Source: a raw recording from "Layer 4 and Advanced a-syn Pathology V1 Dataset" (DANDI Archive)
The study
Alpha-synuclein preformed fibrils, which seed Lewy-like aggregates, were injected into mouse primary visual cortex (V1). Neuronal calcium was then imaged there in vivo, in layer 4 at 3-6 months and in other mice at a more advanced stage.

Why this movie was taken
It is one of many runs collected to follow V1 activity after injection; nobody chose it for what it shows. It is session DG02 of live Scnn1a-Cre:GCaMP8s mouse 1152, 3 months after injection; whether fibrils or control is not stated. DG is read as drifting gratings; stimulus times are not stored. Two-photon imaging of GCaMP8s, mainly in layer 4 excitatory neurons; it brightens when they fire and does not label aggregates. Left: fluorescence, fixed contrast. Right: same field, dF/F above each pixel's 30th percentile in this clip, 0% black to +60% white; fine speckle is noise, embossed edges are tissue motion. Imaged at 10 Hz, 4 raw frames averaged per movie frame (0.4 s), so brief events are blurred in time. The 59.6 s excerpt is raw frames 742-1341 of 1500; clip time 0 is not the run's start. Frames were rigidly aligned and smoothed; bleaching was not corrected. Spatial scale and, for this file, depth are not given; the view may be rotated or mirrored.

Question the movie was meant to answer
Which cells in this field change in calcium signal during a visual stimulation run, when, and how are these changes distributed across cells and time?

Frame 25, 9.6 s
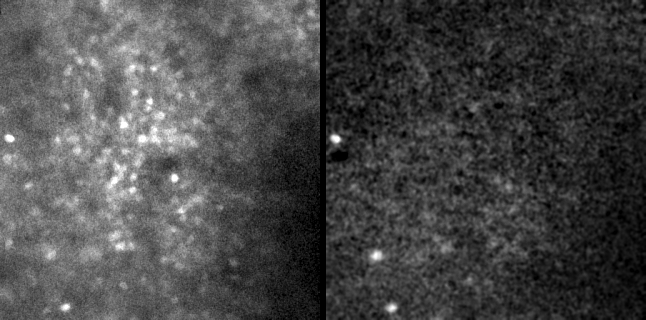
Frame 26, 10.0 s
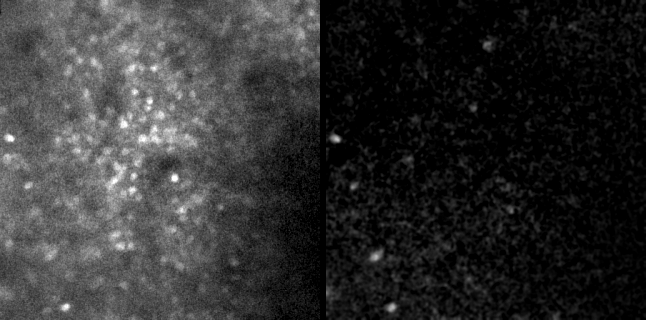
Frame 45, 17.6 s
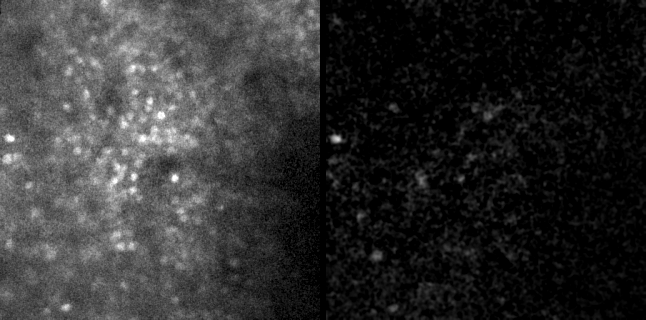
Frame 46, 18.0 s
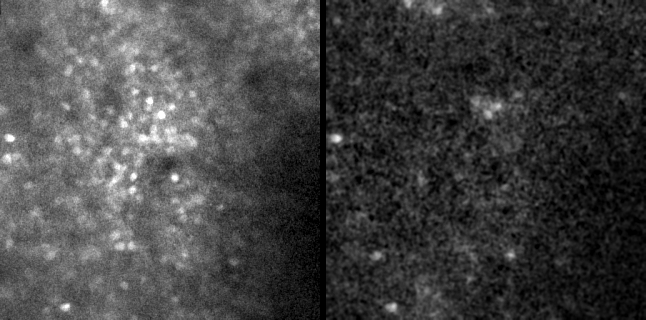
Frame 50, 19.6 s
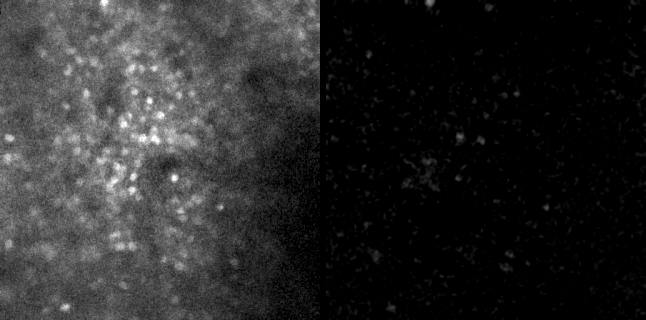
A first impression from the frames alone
The bottommost neuron returns about every 4 s, often with the same upper-cluster neuron. Seen: across the sheets and notes the bottommost cell is raised near 9.6, 13.6, 18.0, 22.0, 26.8, 30.4, 34.0 and 38.4 s. It is weak or absent in most sampled frames between (11.6, 19.6-20.4, 23.6-25.2, 28.8, 32.0, 35.6-37.2 s). Upper-cluster cells are raised at 13.6, 18.0, 22.0, 34.0 and 38.0 s, some in the same frames. Known: grating runs often use fixed on/off cycles, and an untuned onset response would repeat with each trial. Inference: this pair may reveal the missing stimulus clock, or a slow intrinsic rhythm of the network. The notes treat these as separate episodes. After about 39 s the cell is mostly quiet, apart from a weak rise at 50.8 s, so the rhythm is lost or the response adapts. Uneven frame sampling could exaggerate the regularity.

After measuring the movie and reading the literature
A 4-second stimulus clock seen in neurons
One neuron brightens about every 4 seconds throughout the clip, as do 25-31 of 150 measured spots, and the same rhythm appears in all four visual-stimulation clips but in neither of two clips without stimulation, so it most likely reflects the unrecorded timing of the visual stimulus.

What cannot be tested comes first: no stimulus log exists for this run, and there is no spontaneous clip of this mouse at the same age. The link to the stimulus is therefore an inference.

The first reader saw a neuron at the lower left edge brighten about every 4 s, often with a cell of the upper cluster. The rhythm is real. Using all 150 frames and subtracting the local background, the neuron peaks in 14 of 15 cycles, and none of 5,000 block shuffles matched its 0.246 Hz peak. Two parts of the description are wrong. The rhythm is not lost after 39 s; it weakens but remains significant (42% of variance, p=0.0004). And the pair is not special: 31 of 150 activity-picked spots, or 25 of 150 picked by brightness alone, follow 0.25 Hz, against 0-2 at control frequencies. The upper cell takes part unevenly, and its correlation with the bottom cell is -0.22 after 39 s.

The main evidence is in the other movies. All three other stimulation clips show the rhythm (29, 18 and 19 of 150 brightness-picked spots); neither spontaneous clip does (0 and 0 of 150), although an injected rhythm of half the trace's standard deviation was found there in 88-89% of trials. Cells chosen on odd cycles keep their timing on even cycles in the four stimulation clips but not in the two spontaneous ones. Frame averaging, baseline and excerpting were identical in both kinds of clip and so do not produce it.

Some measurements speak against a simple reading. The field mean, the dimmest region and 10 of 150 dim control spots also carry 0.25 Hz in the main movie, so neuropil or screen light contributes. Timing relative to file start differs between files. One spontaneous clip's population mean has a small peak near 0.255 Hz, without significant cells beyond chance.

I infer that these four runs had a stimulus period of about 4.0 s. Whether that is a trial, an on/off cycle or a slow drift is unresolved: timings cluster, yet spread stably over 2-3 s. "Untuned" and "adapting" are untested.

No paper for the dataset was found. The nearest one opened, PMC6971207, already shows stimulus-driven calcium responses with within-session adaptation in Scnn1a-Cre layer 4 neurons. What is left is practical: a missing stimulus period can be estimated from the cells in these four clips. Nothing here bears on synuclein, since treatment is unknown.

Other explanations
1) Intrinsic slow rhythm: about 3%. Against: same period in 3 mice, absent in 2 of 2 spontaneous clips with adequate sensitivity. Not excluded: a rhythm present only in a state that occurs in stimulation runs.
2) Motion, screen light or acquisition artefact as sole cause: about 3%. For: field mean carries it in all four stimulation clips (F 12.7, 5.8, 8.7, 10.2), the dimmest region in three (main, 1238, 1807), dim spots 10, 17, 8, 3 of 150; motion F up to 2.9 in other6. Against: no motion peak in the main movie; brightest 0.25 Hz sites are spot-shaped; cells have different stable phases. Screen light would itself mark the stimulus.
3) Chance or uneven sampling: under 1% (p=0.0002, all 150 frames).
Raw-data handling: averaging 4 frames, the 30th-percentile baseline and the 59.6 s excerpt were the same in spontaneous clips, which lack the rhythm, so they do not create it. A screen flicker aliased by the 10 Hz scan cannot be fully excluded.
Within the stimulus reading: (a) trial/onset cycle: phases cluster (Rayleigh p .0007-.019); (b) drift-following or ON/OFF mixture: stable peak times spread over 2-3 s. Not separable. "Untuned" and "adapting" are untested (one cell, one minute, unknown stimulus order).
A private link between the two cells: residual r=0.47 in frames 25-98 and 0.32 overall, but total r=-0.22 after 39 s; the pair was picked for coinciding, so weak.

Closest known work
Nearest: PMC6971207 (opened, passages): Scnn1a-Cre layer 4 V1 neurons, somatic calcium transients to grating phase reversals, strong within-session adaptation to a familiar stimulus. Same: stimulus-driven layer 4 calcium responses. Differs: no fibrils, known timing, endoscope, drifting gratings 3 s on/5 s grey. What is left as new: only the ~4 s period of this dataset's unlogged stimulus.
PMC7092962 (opened, passages): about 90% of layer 4 V1 neurons respond to drifting gratings, with slightly lower orientation selectivity at depth. Differs: 6.5 s on/13 s blank, no fibrils. The lower fraction here (25-31 of 150) is not comparable: one frequency, one minute, noisy spots.
PMC11039481 (opened, passages): mouse V1 units phase-locked to grating temporal frequency (F1 at 2 Hz). Differs: electrophysiology, 2 Hz.
PMC8643497 (opened, only reference-list passages matched): synuclein seeding and cortical circuits in vivo; disease model only.
PMC11785254 (opened, one figure-legend passage): synuclein fibrils and cortical phosphoproteome; not visual.

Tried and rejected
Similarity of whole-population patterns between cycles, to find trial blocks: only slow decay, also in spontaneous clips. Aligning phase to absolute run time across files: phases differ, inconclusive. Power at 0.5 Hz: 5, 7, 0, 9 of 150 spots in stimulation clips, a weak harmonic. Motion at 0.25 Hz: none in the main movie. Phase distribution: could not separate trial onset from drift. Odd/even agreement among spots picked on total power (R 0.84-0.90) was circular and is replaced by selection on odd cycles only. Locally dim control spots were not clean: 10, 17, 8, 3 of 150 locked in stimulation clips, against 2 and 1 in spontaneous.

